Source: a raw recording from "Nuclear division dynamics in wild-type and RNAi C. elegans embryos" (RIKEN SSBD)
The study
A collection of 3D time-lapse DIC recordings of early C. elegans embryos, either wild type or with one gene silenced by RNAi, made to measure nuclear division dynamics. This is one recording of many, not chosen for what it shows, and it may be uneventful.

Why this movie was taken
It records one embryo after RNAi of mel-32 (C05D11.11); the record lists two other mel-32 RNAi recordings and four wild-type (N2) ones. Imaging is label-free DIC, so there is no fluorescent marker and grey levels show optical relief, not a molecule. The six panels are six focal planes of the same embryo, 3.5 µm apart, in reading order; a nucleus can pass from one panel to the next. Scale 0.158 µm per pixel. There are 174 frames, 40 s apart, from 0 to 115.3 min; time since fertilisation is not recorded and anterior is not marked. Each frame was shrunk and divided by its median brightness, so overall brightness changes over time cannot be read. In this copy 149 frames are missing and black, leaving about 25 usable; events in the gaps cannot be seen or timed precisely.

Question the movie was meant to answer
When and where do nuclei divide in an early embryo after mel-32 RNAi, and does this differ from wild type?

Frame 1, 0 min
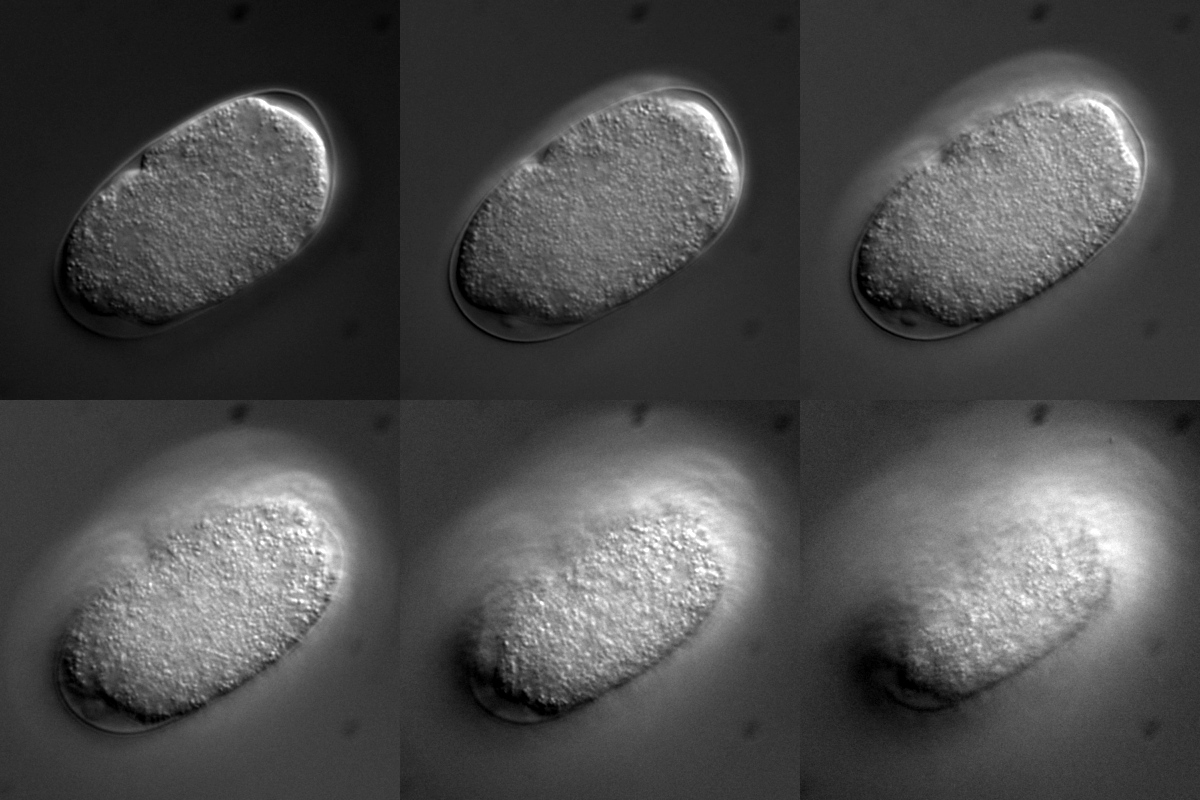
The system is a *C. elegans* embryo, apparently still a one-cell zygote, inside its rigid eggshell. Yolk granules fill the cytoplasm and give the rough DIC relief; nuclei exclude them and normally appear as smooth discs. In wild type, the sperm centrosome polarises the actomyosin cortex, the anterior cortex ruffles, a transient pseudocleavage furrow forms, and the maternal and paternal pronuclei meet before an asymmetric first division into a larger AB and a smaller P1. *mel-32* encodes serine hydroxymethyltransferase, which feeds one-carbon units into thymidylate and purine synthesis. Its maternal loss is embryonic lethal, so knockdown could plausibly slow DNA replication and lengthen cell cycles, but one recording can only suggest that.

At this moment the zygote is probably between the end of meiosis and pronuclear migration. No membrane divides it, and no distinct pronucleus shows in any plane; pronuclei may still be small or hidden by granules. The cortex is indented on one flank and pulls away from the shell at both ends, consistent with contractile ruffling or early pseudocleavage rather than cytokinesis. A small body lies in the gap at one end, possibly a polar body, which would tentatively make that end anterior.

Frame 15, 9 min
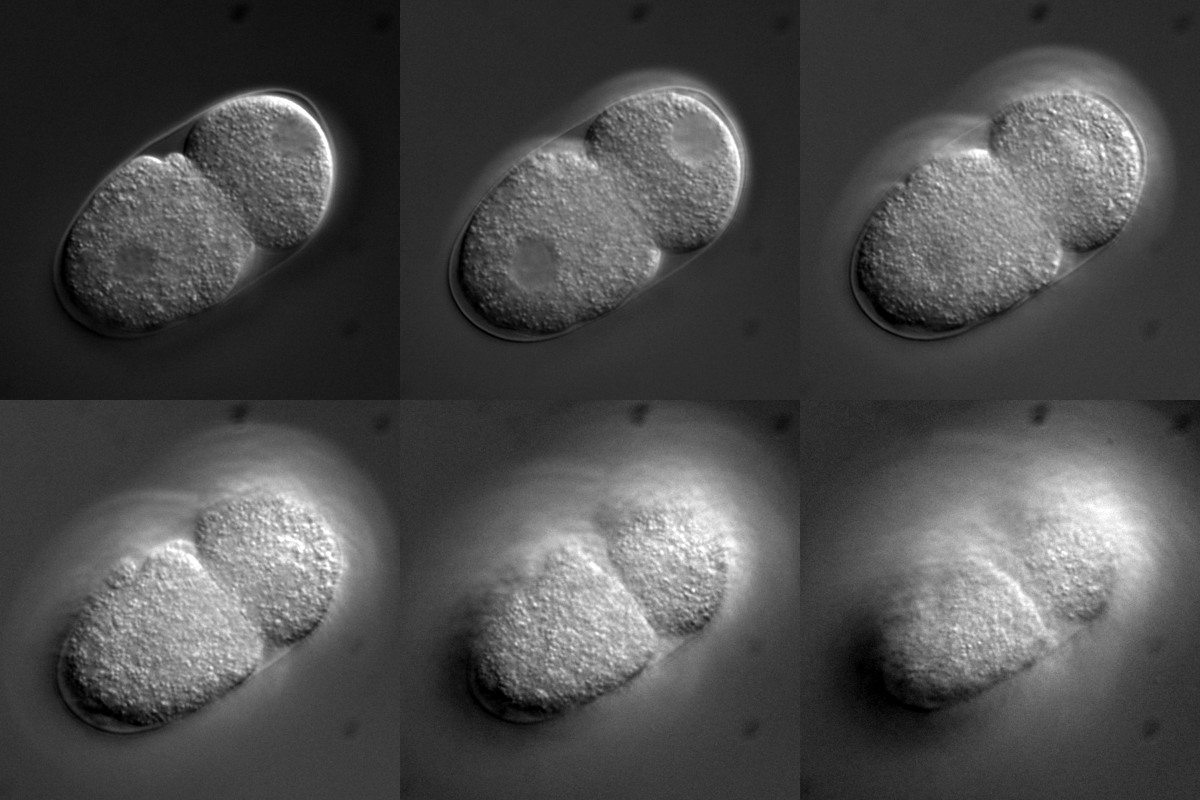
The zygote is in deep pseudocleavage, with its two pronuclei now visible and still far apart. A furrow from both flanks pinches the cell into a larger anterior and a smaller posterior lobe. It looks like cytokinesis, but no distinct membrane line crosses its middle in the second plane. A full mitosis with two rebuilt nuclei would also be very quick for the 9 min since a zygote with no visible spindle.

Each pronucleus is a smooth, granule-free disc about 7–8 µm wide, clearest in the second plane. The one a little over a quarter of the way along from the putative anterior end is presumably maternal. The other lies against the posterior cortex and is presumably paternal, near the sperm centrosomes that polarise the cortex. This supports the possible polar body as an anterior marker.

The anterior cortex bulges in small lobes beside the furrow, while the posterior cortex is smooth. In wild type, PAR polarity concentrates contractile actomyosin anteriorly, and the pseudocleavage furrow forms at the edge of that domain; the same is probably happening here. *mel-32* RNAi has not prevented polarised contractility or pronuclear formation.

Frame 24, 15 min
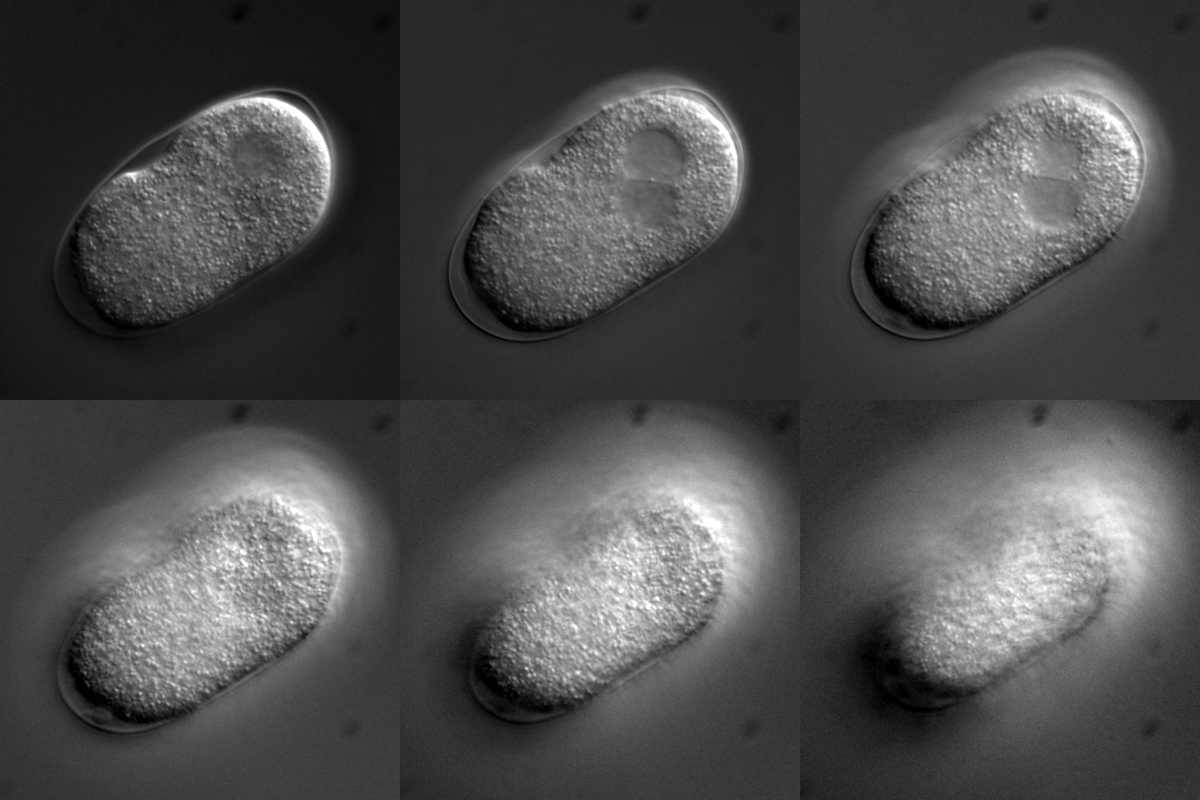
The zygote's maternal and paternal pronuclei have met in the posterior half. The maternal pronucleus moved posteriorly by about 4 µm between 9 and 11 min, from a little over a quarter to about two fifths of the way along, while the paternal one stayed by the posterior cortex. By 15 min two granule-free discs press together along a flat interface, about two thirds of the way toward the posterior. In wild type, dynein draws the maternal pronucleus along microtubules from the sperm centrosomes; that probably happened here.

The pseudocleavage furrow has relaxed to a shallow flank notch, and the cytoplasm is continuous in every plane, consistent with falling actomyosin contractility. Failed cytokinesis could also leave two nuclei in one cell, but the directed migration and posterior meeting fit pseudocleavage better. Pronuclear meeting therefore occurs after *mel-32* RNAi; centration and rotation should follow.

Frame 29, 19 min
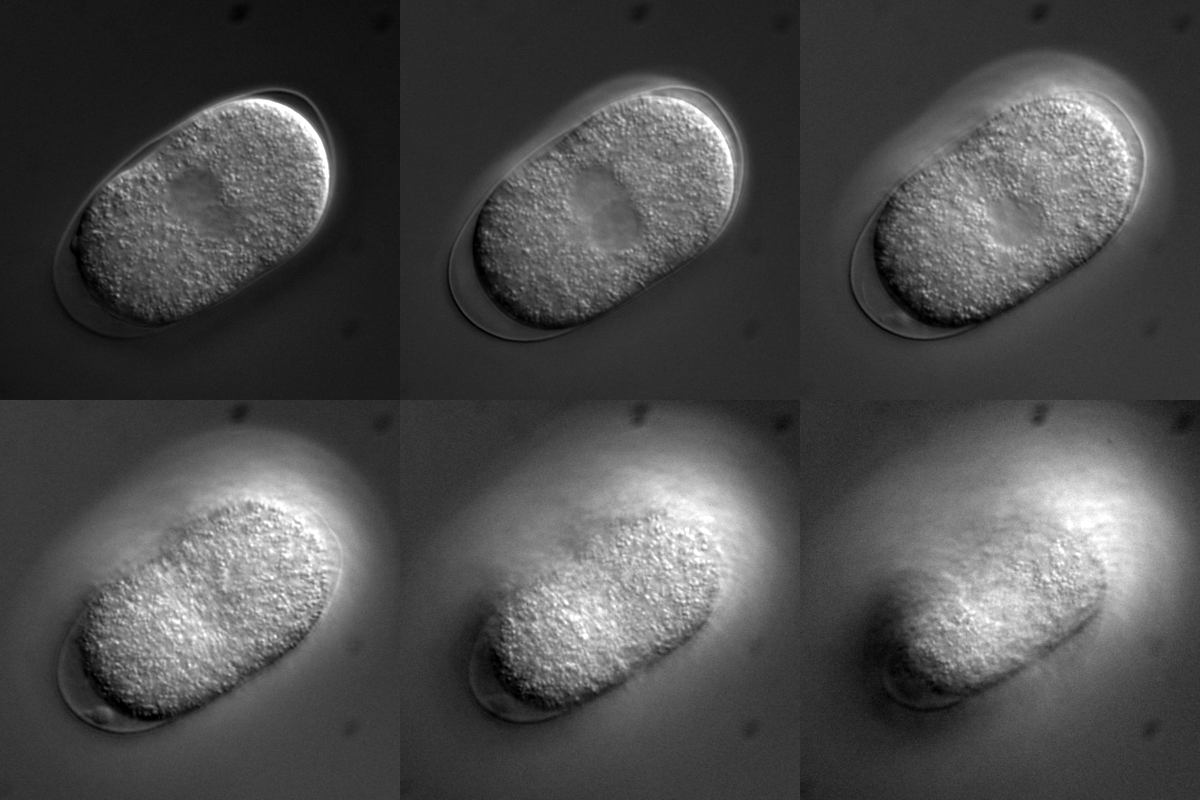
The joined pronuclei have left the posterior half and now sit near the middle of the zygote, so centration has occurred. The pair has moved forward by about a fifth of the cell's length in under 4 min. The line joining the two pronuclei now runs across the long axis, so their interface lies almost along the anterior–posterior axis. In wild type the centrosomes lie at opposite ends of that interface, and dynein pulling on their microtubules centres and rotates the whole complex. This change in orientation fits such a rotation, although the centrosomes are not clearly resolved.

The interface between the pronuclei is still visible, but their interiors have become mottled, probably because chromosomes are condensing. The zygote is therefore probably in late prophase, close to envelope breakdown, and no spindle is evident yet.

The pseudocleavage notch has gone, leaving a smooth oval cell with no dividing membrane, as expected once cortical contractility falls. Up to this point, *mel-32* RNAi has not blocked pronuclear centration.

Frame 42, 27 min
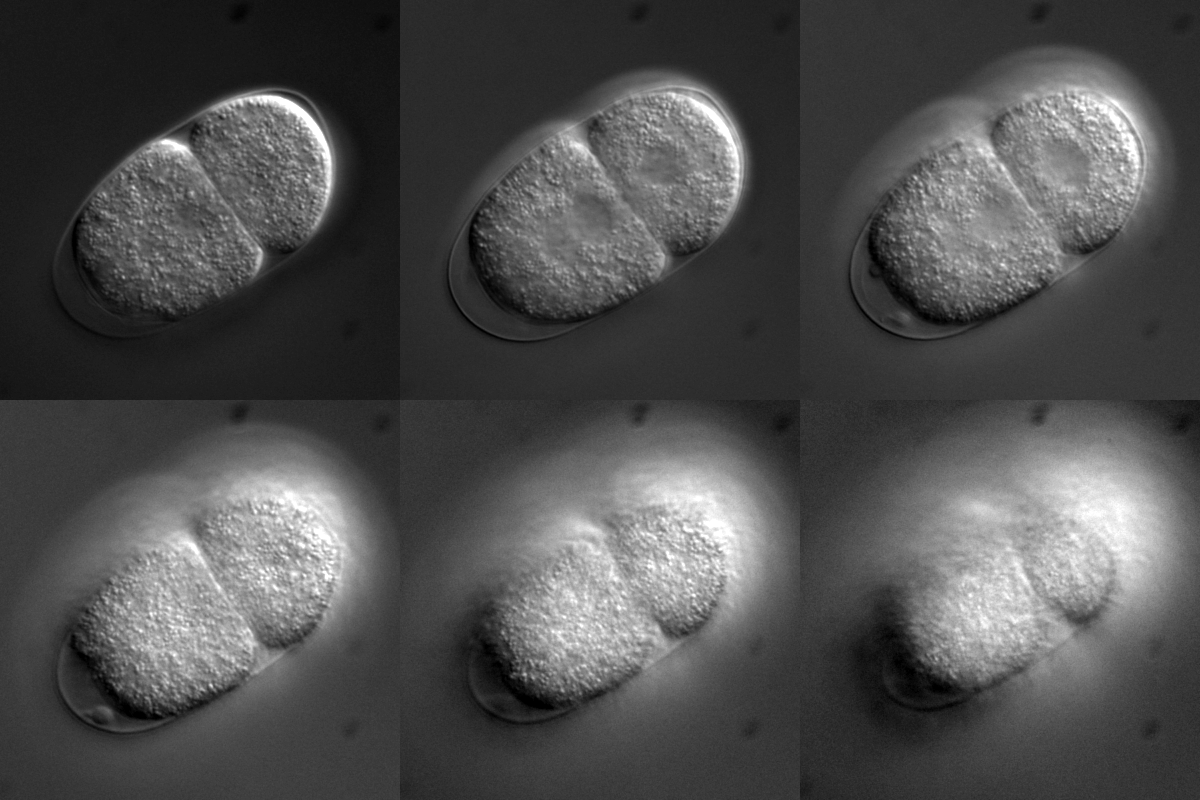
The zygote has gone through its first mitosis and cytokinesis, producing a larger anterior AB and a smaller posterior P1. By 21 min the two pronuclear outlines and their interface had gone. In their place lay one granule-free, lens-shaped clearing tapering along the long axis, as expected of a spindle. Its centre had moved about 2–4 µm posteriorly, from the middle of the cell to about three fifths of its length. In wild type, PAR polarity strengthens dynein-based pulling on the posterior spindle pole, and that probably displaced the spindle here.

By 27 min a continuous membrane separates the daughters, a little over half the cell's length from the putative anterior end. Unlike the pseudocleavage furrow, it fully partitions the cytoplasm. P1 has a rebuilt nucleus, clearest in the third plane. AB's is probably the smooth patch near the new boundary, but a paler clearing extends anteriorly, perhaps a centrosomal region.

Envelope breakdown, segregation and cleavage fit within about 9 min, so *mel-32* RNAi did not block or grossly prolong this division. The second-round interphases will be more informative about replication.

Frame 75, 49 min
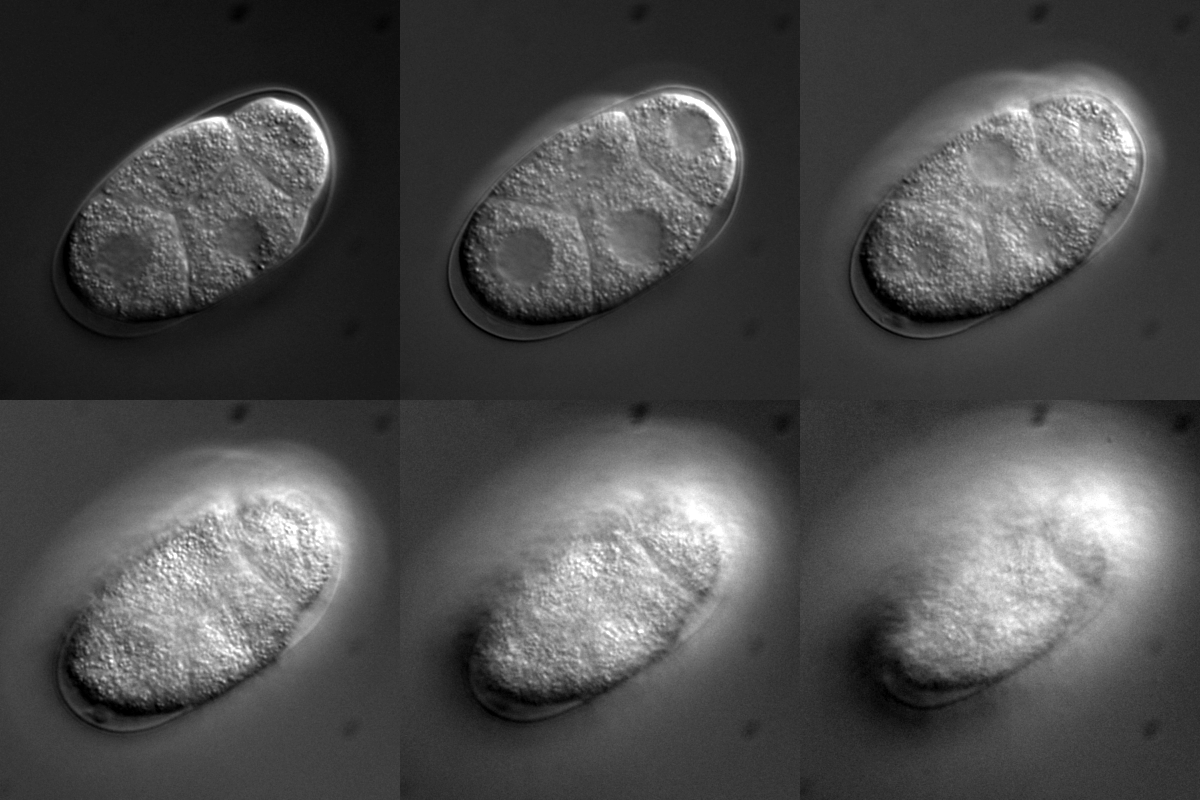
The embryo has completed the second division round and is now a four-cell diamond: presumably ABa anteriorly, ABp and EMS on opposite flanks, and a visibly smaller P2 posteriorly. At 31 min, AB and P1 were still in interphase. AB's nucleus had moved from the boundary to the cell centre, and P1's toward the posterior cortex. AB's nucleus thus entered the earlier clearing, which supports that area being centrosomal.

Both mitoses fell in the gap, so the usual lead of AB over P1 cannot be tested. One flank cell borders ABa broadly and reaches farther posteriorly along its side, so it is probably ABp. The other reaches farther anteriorly past ABa and is probably EMS. In wild type, the eggshell constrains AB's spindle and tilts it, producing this arrangement.

All four cells have granule-free nuclei, EMS's lying deepest, so all are probably back in interphase. Both divisions finished within 18 min of a two-cell interphase, so *mel-32* RNAi has not arrested replication; a slower cycle remains possible.

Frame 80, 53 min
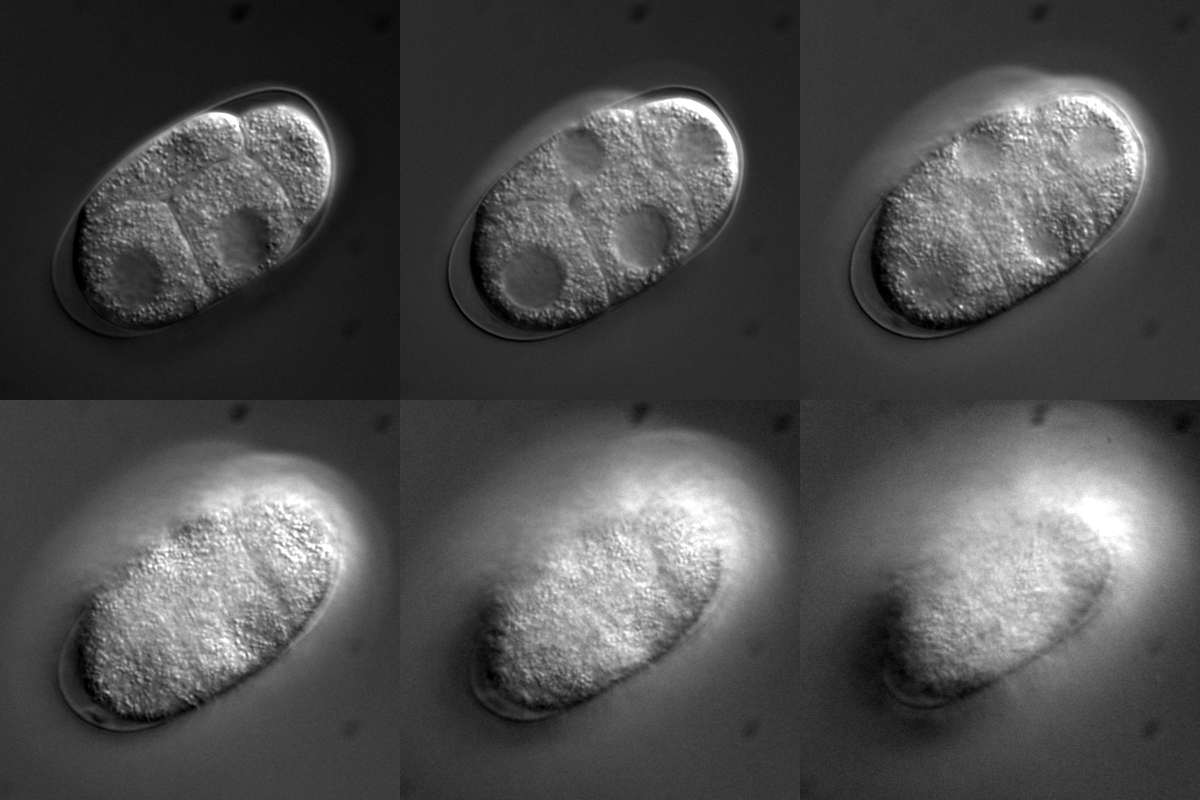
The embryo remains at the four-cell stage, with all four cells in interphase or perhaps early prophase. ABa and ABp, the two AB daughters, have rounder, sharply bounded nuclei that appear slightly larger than at 49 min. This fits nuclear growth by import while DNA replicates, though a small depth change could also sharpen the outlines. In other work ABa and ABp divide nearly together [PMC5058509], so their matched nuclei suit sisters. No spindle or cleavage furrow shows.

The cells have also shifted against one another. EMS's nucleus is now clear one plane shallower, while P2's is clearer one plane deeper. Opposite movements argue against simple focus drift and suggest slight rolling or tilting. The gap between ABa and the anterior shell has widened, and the gap beside ABp and P2 has closed, so the cells have repacked slightly toward the posterior, probably through changing cortical tension and adhesion.

This interphase is long. It is about 33 min since the zygote's envelopes broke down, whereas in three wild-type recordings ABa and ABp lost theirs after about 28–29 min. The embryo is therefore at least 3–4 min behind those controls, although a cooler stage would do the same as *mel-32* RNAi.

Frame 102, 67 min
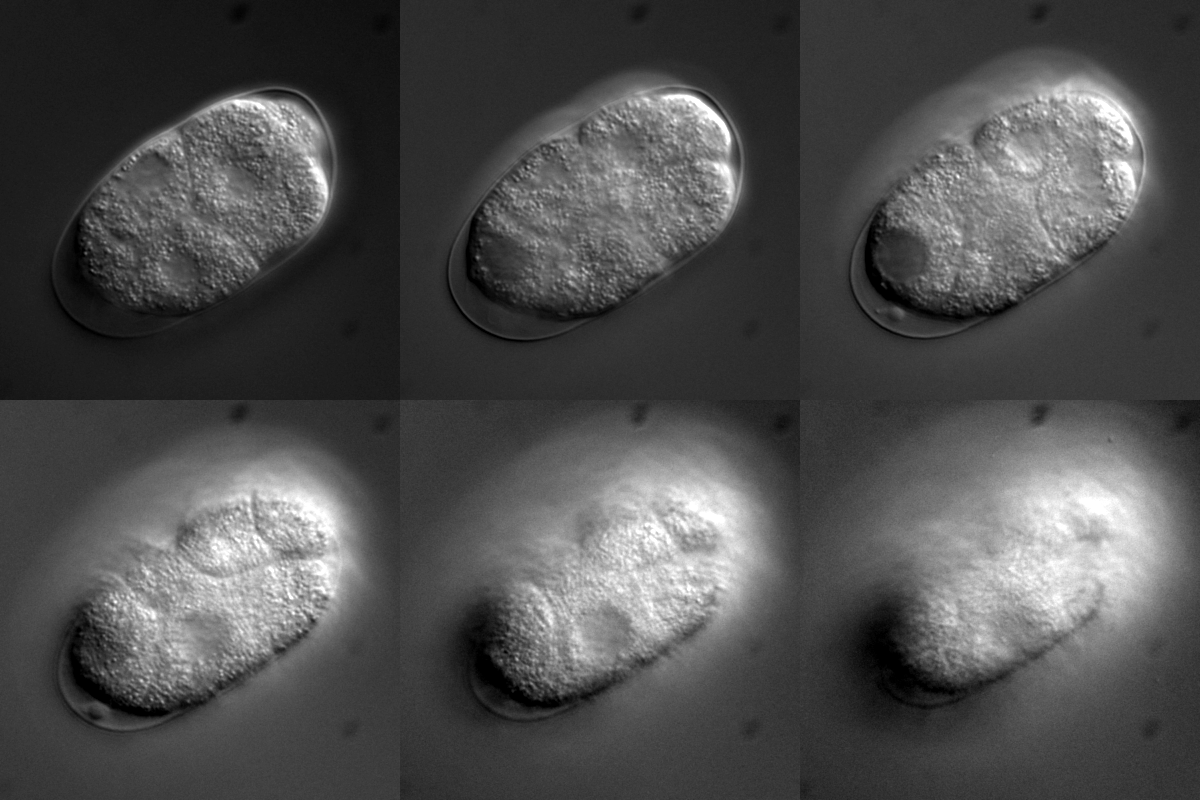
The embryo has completed most or all of the third division round and is probably at seven or eight cells. At least six granule-free nuclei now lie at different depths. Some near the anterior half sit in the shallowest plane, while others are two to four planes deeper, including a large, sharp-edged one against the anterior cortex. This layering fits ABa and ABp dividing roughly left–right, across the focal planes, as in wild type, although the spindles fell in the gap.

At the posterior, where P2 was a single cell, a notch and new membranes now separate smaller cells. P2 has therefore probably divided into C and P3, but an EMS daughter could be one of these cells. Deep clefts on the flank suggest that rounded cells have repacked within the shell. The small body in the anterior gap is clearer, supporting its identity as a polar body.

Several divisions fit within 14 min, so *mel-32* RNAi has not arrested cycling. Lineage-specific delays cannot be measured here.

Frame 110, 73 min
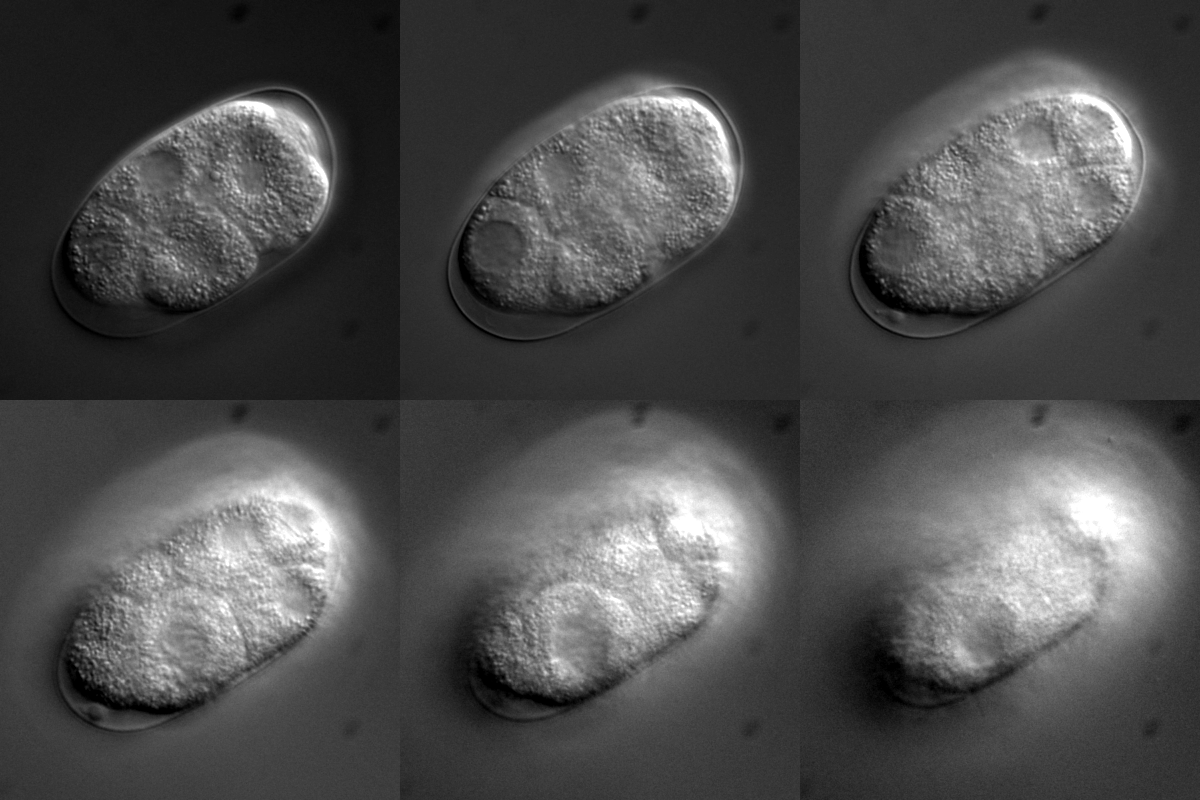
The AB descendants are probably approaching their next mitosis while the whole embryo repacks. The anterior cell's nucleus has grown and become a large, sharply outlined disc, as expected late in interphase or in prophase. A neighbouring cell in the shallowest plane has rounded up, and the nucleus it showed at 67 min is no longer distinct. That could be envelope breakdown, but a nucleus moving out of focus would look the same, and I see no spindle.

The cells are also sliding past one another. The anterior nucleus, sharpest in the third plane at 67 min, is now sharpest in the second, while a more central nucleus has spread deeper. These opposite shifts argue against focus drift. The deep cleft on one flank has closed as its neighbours pressed together, and a new notch has opened on the other flank, probably reflecting changing adhesion and cortical tension.

Small posterior cells keep distinct nuclei and boundaries. No completed division is evident, so *mel-32* RNAi timing remains untested here.

